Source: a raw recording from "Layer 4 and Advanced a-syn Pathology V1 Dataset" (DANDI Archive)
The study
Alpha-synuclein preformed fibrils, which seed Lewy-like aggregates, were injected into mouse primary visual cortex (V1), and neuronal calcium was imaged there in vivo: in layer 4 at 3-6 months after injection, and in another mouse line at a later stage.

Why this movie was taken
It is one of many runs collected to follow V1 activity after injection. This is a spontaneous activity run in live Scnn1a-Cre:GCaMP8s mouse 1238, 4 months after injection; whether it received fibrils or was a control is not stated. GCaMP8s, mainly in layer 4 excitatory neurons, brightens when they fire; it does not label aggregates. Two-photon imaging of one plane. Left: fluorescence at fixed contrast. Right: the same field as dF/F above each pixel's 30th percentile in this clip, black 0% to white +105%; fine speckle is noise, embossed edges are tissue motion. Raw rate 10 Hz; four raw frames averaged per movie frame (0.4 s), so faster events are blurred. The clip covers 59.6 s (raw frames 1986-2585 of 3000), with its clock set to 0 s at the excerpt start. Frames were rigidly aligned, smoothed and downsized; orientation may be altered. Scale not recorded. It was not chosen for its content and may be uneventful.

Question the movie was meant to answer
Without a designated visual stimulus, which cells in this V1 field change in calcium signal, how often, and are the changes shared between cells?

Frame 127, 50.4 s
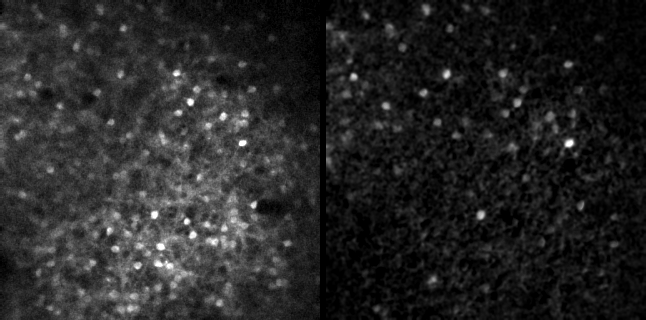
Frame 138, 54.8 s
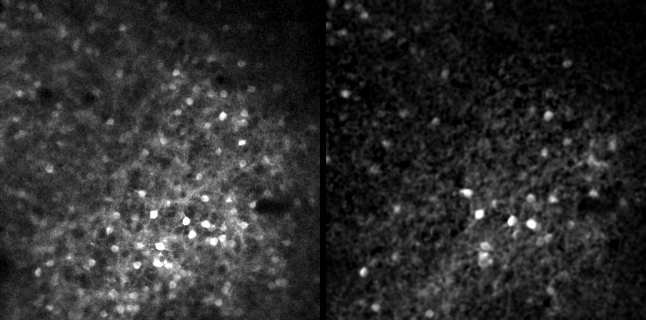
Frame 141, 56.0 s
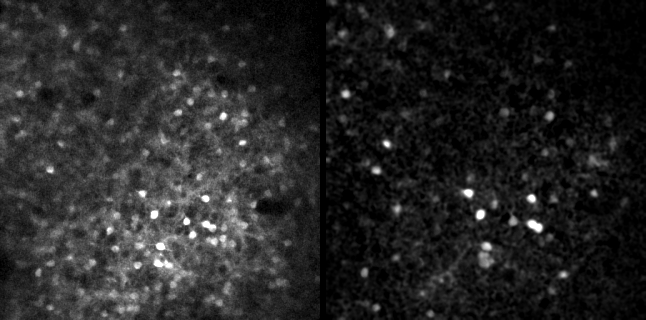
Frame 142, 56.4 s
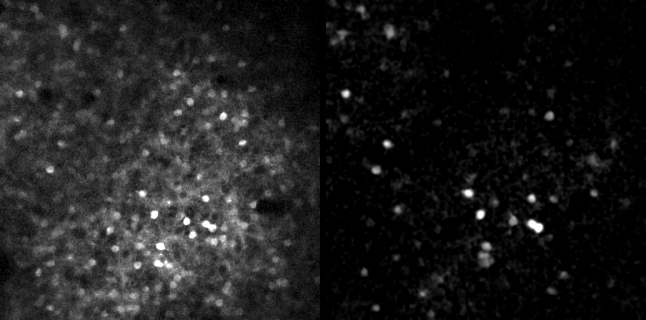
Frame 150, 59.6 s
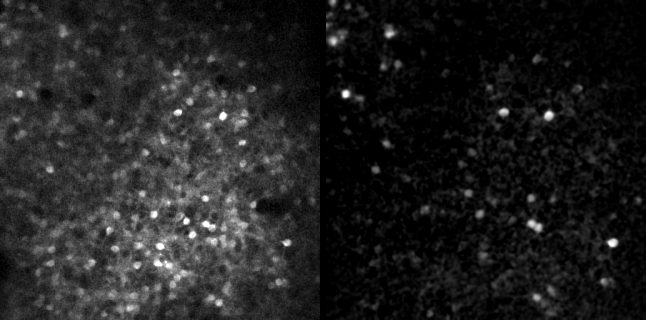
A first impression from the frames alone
Selective shared event near 55 s, with local neuropil rise and separate decays. Seen: about twenty neurons step up across 54.8-55.6 s, roughly four times the clip's average for so short a window. Lower neuropil rises by about 16%, and the haze fades before the strong somata. Most cells do not join, and joiners part within 1-2 s. Known: recurrent layer 4 circuits amplify thalamic input and can produce brief shared events. Inference: a common input or brain-state change selected a local subnetwork plus distant partners. This is the clearest departure from the clip's otherwise staggered firing.

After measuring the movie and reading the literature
Part of layer 4 switches on together once
In one mouse's visual cortex with no designated stimulus, 19 of 222 detected cells, 14 of them in one part of the view, brightened strongly within about a second; group events also occur in other recordings, but only this one of 36 tested was confined to a region, and its cause is unknown.

Tests this claim would need but could not have: the 10 Hz traces, the full 3000-frame run, and running, pupil, LFP or stimulus records. The cause is therefore untested, as is whether the same cells recur in the full run or other runs.

What is seen: layer 4 cells in this field mostly fire at staggered times, but around 55 s, 19 of 222 make a strong step within 1.2 s, four times the clip average and above the 99% shuffled maximum of 14. At frame 138, 27 cells step up and none down. Fourteen of the 19 lie among 96 lower-cluster cells, so most neighbours stay out. The group survives full neuropil subtraction (19) and, reduced to 15, removal of the whole-field signal, both against a null of 13. The first reader's count, ratio and place are right.

The haze is only partly local. Lower neuropil reaches its clip maximum, +20%, but far left and top rise by 5-7 points too. A lower-minus-top excess remains and is gone within 0.8 s of its peak. The later fading is largely a whole-field dimming, with 11-13 cells stepping down, and a block-wise neuropil test did not rank this event in the top five. Half-decays of 0.4-3.6 s are affected by display clipping.

By count it is not unique: frame 103 equals it and frame 35 exceeds it at a looser threshold. Coactivation above shuffle appears in 5 of 5 other movies, one of them a grating run, but only 3 of 5 for strong steps or after whole-field removal. By place it is unusual: of 36 large events over six movies, it alone passes the regional test (family-wise p <0.001), although a pair-distance test was weak (p 0.044).

Could the processing make it? Averaging four frames hides onset order within 0.4 s and may merge staggered onsets, but not create a four-fold count. The right panel's 30th-percentile baseline was not used. The excerpt ends 4.4 s after the event, which truncates decays. Rigid alignment leaves little residual motion, yet a small lasting image change begins at frame 138, so a body movement may accompany it.

Most likely this is an ordinary spontaneous event with shared input to part of the field; that source is inference, and visual input remains possible. A selected subnetwork is not shown: overlap with other large events is 0-2 cells. The nearest paper opened describes spontaneous ensembles in layer 2/3; what is left as new is one regional event in layer 4. Treatment is unknown, so nothing follows about fibrils.

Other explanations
1. Tissue motion or plane shift as the main cause: about 5%. Against: 27 up/0 down at frame 138; onsets survive non-rigid correction. For: similarity of the masked field fell from about 0.980 to 0.969 at frame 138 and stayed low. A body movement or arousal change accompanying real firing would fit; not recorded.
2. Neuropil or whole-field bleed into cell masks: contributes but is not enough. At z>3 the count falls from 54 (no subtraction) to 35 (0.7) to 32 (1.0); removing the whole-field signal cuts strong joiners from 19 to 15, still above the 99% null of 13.
3. Chance overlap of independent cells: excluded at p<0.01 by circular shift, which ignores the shared slow rhythm; whole-field removal addresses that in part.
4. Retinotopic visual input (static screen, light leak, eye movement): about 25%, overlapping with the best explanation; a confined region would suit it. Not testable here.
5. Fibril-related hypersynchrony: under 5% as a supported claim. Untestable, since treatment is unstated for every mouse.

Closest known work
Nearest: PMC8376248 (opened, passages): spontaneous coactive ensembles in awake mouse visual cortex, with population peaks judged against circularly shifted rasters. Same: area, phenomenon, null. Differs: layer 2/3, no fibrils in the passages read, many sessions. Left as new here: one layer 4 event confined to a region with a local neuropil rise.
PMC6737089 (opened, passages): spontaneous ensembles of highly variable size in L4 and L2/3. Differs: auditory cortex, grouped irrespective of spatial location.
PMC5519560 (opened, passages): V1 L2/3 neuropil noise correlations coherent over at least 200 µm, discussed as shared input. Differs: layer, visual stimulation; scale unknown here.
PMC8643497 (opened, passages): striatal fibrils; S1 L2/3; raised spontaneous activity and whisking-associated correlation, no difference in stationary correlation. Differs: area, layer, injection site; treatment here unknown.

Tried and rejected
Plane shift as main cause: rejected by up/down asymmetry; the small lasting image change remains unexplained. A weighted-draw overlap test let single-onset cells join two events and was replaced by an onset-count-preserving shuffle. A regional-turnover claim was dropped after the family-wise test left only this event. Matching cells to the same mouse's other runs failed: best correlation 0.195 at the edge of the rotation range, small overlap, so recurrence across runs is untested. A whole-field rhythm near 0.28 Hz was seen; its cause is unknown. Not runnable here: 10 Hz traces and the full 3000-frame run, since only the averaged excerpt is available.

